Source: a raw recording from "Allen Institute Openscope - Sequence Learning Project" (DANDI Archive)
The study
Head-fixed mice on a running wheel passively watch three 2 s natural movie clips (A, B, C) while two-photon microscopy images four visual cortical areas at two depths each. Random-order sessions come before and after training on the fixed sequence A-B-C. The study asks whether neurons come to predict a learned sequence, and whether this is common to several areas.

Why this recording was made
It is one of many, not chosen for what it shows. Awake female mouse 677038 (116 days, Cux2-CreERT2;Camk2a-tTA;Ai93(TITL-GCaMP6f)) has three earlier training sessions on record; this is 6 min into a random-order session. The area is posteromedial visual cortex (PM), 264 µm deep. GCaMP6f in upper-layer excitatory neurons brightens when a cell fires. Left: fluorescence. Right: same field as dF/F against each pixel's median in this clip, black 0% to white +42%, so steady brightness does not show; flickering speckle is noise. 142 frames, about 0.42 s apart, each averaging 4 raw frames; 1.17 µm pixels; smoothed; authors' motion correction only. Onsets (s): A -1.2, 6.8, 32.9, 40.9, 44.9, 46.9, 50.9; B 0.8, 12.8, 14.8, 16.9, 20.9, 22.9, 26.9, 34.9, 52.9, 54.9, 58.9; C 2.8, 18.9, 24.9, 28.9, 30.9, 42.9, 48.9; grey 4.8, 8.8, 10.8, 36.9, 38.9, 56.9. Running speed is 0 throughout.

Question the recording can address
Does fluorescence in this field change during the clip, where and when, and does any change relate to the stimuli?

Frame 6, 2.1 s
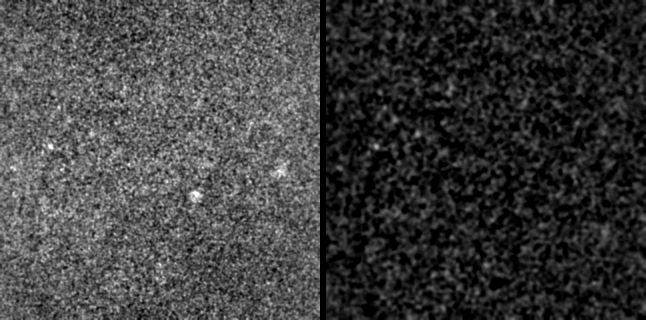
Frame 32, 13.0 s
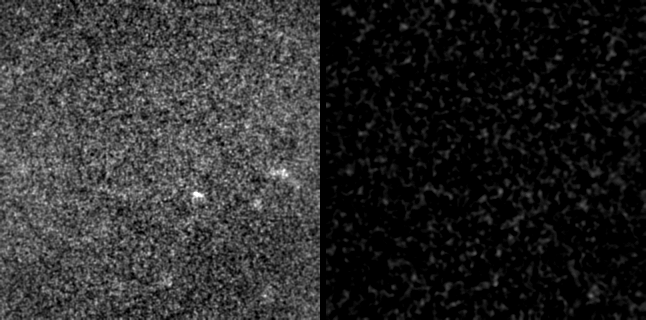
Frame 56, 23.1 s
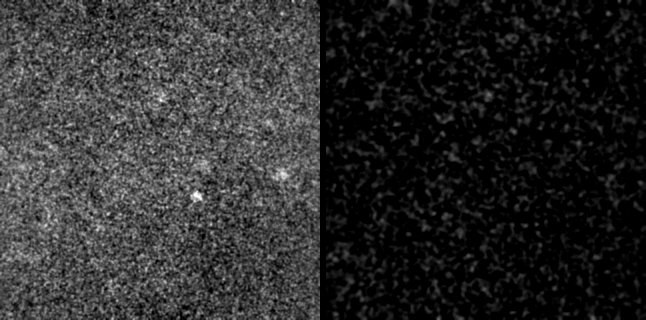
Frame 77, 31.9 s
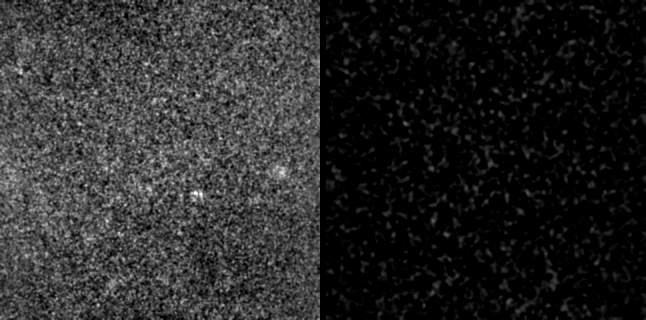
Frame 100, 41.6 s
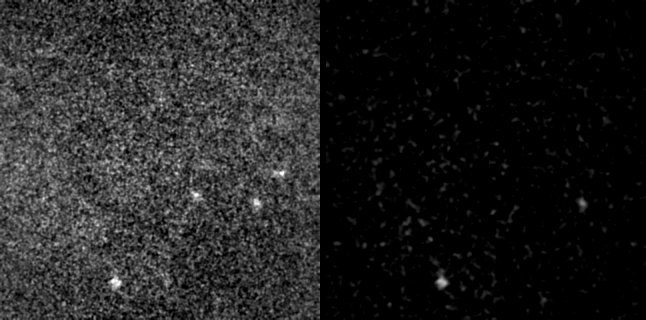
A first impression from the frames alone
The pair that fired in A fired only in the two As that followed grey. The notes treat this pair as unreliable because it fired in the As at 6.8 and 40.9 s but not in those at 32.9, 44.9, 46.9 or 50.9 s. By the onset list, the two responding As are the only ones known to follow grey; the four silent ones followed C or A. The frames at 8.4, 41.6 and 42.0 s show both cells bright together. The B that followed grey at 12.8 s did not visibly recruit the pair, so grey-to-movie contrast alone seems insufficient. Inference: two neurons may prefer A after release from adaptation to recent movies, or A as the start of a sequence after a gap. Cautions: the pattern was found post hoc; two of six As matching by chance has odds of about 1 in 15 before counting the other cells tried; the bursts came about 0.8-1.6 s into the first A and 0.3-1.1 s into the second; and one of the cells also fired in grey.

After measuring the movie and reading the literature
One neuron answers clip A mainly after grey
In one mouse, one visual-area nerve cell fired about 0.7 s into the same film clip on 3 of 3 showings that followed a blank grey screen, in two recordings a week apart, but only once and more weakly in 7 clean showings that followed another clip; the cause is untested, and brightness before the clip or chance could explain it.

Two cells in posteromedial visual cortex were said to fire in clip A only when A followed grey. The pixels agree, but the two cells differ.

The lower cell (L) fired twice in a minute, 0.77 and 0.71 s into 2 of 2 As after grey, and in 0 of 4 fully seen As after C or A. The right cell (R) joined in both, at unequal latencies, but its largest burst lay in grey; it is active in and around grey and silent in the two other sessions of this field.

Picking L from one movie is weak evidence for a history effect: randomised data give some such cell in 16-30% of shuffles. The same field was recorded a week earlier. There the only A after grey drove L at +0.74 s, the largest such response of 47 ROIs. Locking to A-after-grey across both sessions is unlikely by shifting (family-wise below 1/5000; held-out cell 0.014-0.028). But that tests locking, not history. For history the count is 3 of 3 against 1 of 7 clean trials (P 0.033, post hoc), and the held-out session holds a single positive trial.

Several measurements go against a tidy story. In the earlier session 4 of 5 bursts of L were elsewhere, the largest in a C after B, one in an A after A. In training, its three bursts straddled the C-to-A boundary. So L is neither strictly A-selective nor always silenced by a preceding clip.

Projection and excerpting: each frame averages four raw frames in one plane, so averaging only blurs timing to about 0.4 s and can hide weak responses; it cannot create a cell-shaped transient. The field did not shift, the probable light leak is uniform and subtracted, and ROI size does not matter. Excerpting is the real risk: one minute of a long session holds two As after grey, and selection of that minute with that cell could inflate the contrast.

The cause is untested. Screen brightness before A, judged by the leak, separates grey from clip trials without overlap, and A never follows B here, so luminance, pattern adaptation and arousal cannot be told apart; pupil and gaze are unknown. Time since the last A alone does not explain it. Learned sequence start has no support: in training A follows C.

The nearest paper I opened (PMC8397750) already describes timed, unreliable movie episodes in V1. What is left is one PM cell in one mouse whose failures line up with the preceding item. The full sessions, with A after B, would settle it.

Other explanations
1. Chance unreliability of a movie-driven cell (about 0.4). For: 3 positive trials, post-hoc choice, one A-after-A success, strong response to one C; movie episodes are stochastic (PMC8397750). Against: 3 of 3 and matched latency. 2. Luminance history (about 0.3 as the cause if the effect is real). Relative to fitted grey, the leak before A was -7 to +2 after grey and -18 to -46 after clips. These do not overlap, so contrast and luminance history are confounded. Against plain darkening: luminance falls within B and C and L mostly stays silent. 3. Cross-clip adaptation to pattern (about 0.5 if real): fits, but the C after B burst and the A after A burst speak against strict suppression. 4. Arousal, pupil or gaze after grey: untested, no such data; running was 0 in both random-order movies. 5. Learned sequence start (about 0.05): in training A follows C; no naive recording of this cell was available. 6. Artefact (under 0.03): see the projection check in the report.

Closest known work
Nearest, opened: PMC8397750, mouse V1 L2/3 movie responses are sparse, precisely timed episodes whose gain varies across trials and weeks. Same: a fixed-latency episode seen a week apart with uneven success. Differs: V1, one repeated movie; the passages read do not split trials by what came before. Left as new: one PM cell, 3 of 3 against 1 of 7, whose failures line up with the preceding item. Also opened, passages only: PMC3789212, contrast adaptation and temporal context in mouse V1 gratings with grey between stimuli; PMC5298877, contrast adaptation absent in many cells of awake naive mice, which argues against simple adaptation; PMC4537103, a preceding flash changes the response of awake mouse V1 to a later grating within about 2 s; PMC12696618, sequence plasticity in ACC reflects familiarity with the first stimulus, field potentials; PMC12893793, luminance level changes V1 responses differently across cells, at a slower timescale. Abstract only: PMC7540924, temporal-context suppression in mouse superior colliculus.

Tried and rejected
Tests and results, including those against the reading. Context-pure cell count under randomisation: P 0.16-0.30, against. Population effect of grey on A, five movies: mean peak rise +0.33 z, P = 0.017; cells responding P = 0.052; mean z P = 0.047; but all clips P = 0.115, B and C P = 0.45, and the opposite sign in one mouse: not claimed. Other bursts of L: 4 of 5 in the earlier session and 3 of 3 in training are not A after grey, against selectivity. Luminance separation: confounded, cannot be resolved. A-specific recovery time: contradicted by A at 32.9 s. Label check: 29/29, 26/29, 27/29. ROI radius and window: same outcome. Motion and light leak as causes: rejected. R as an A cell: rejected.

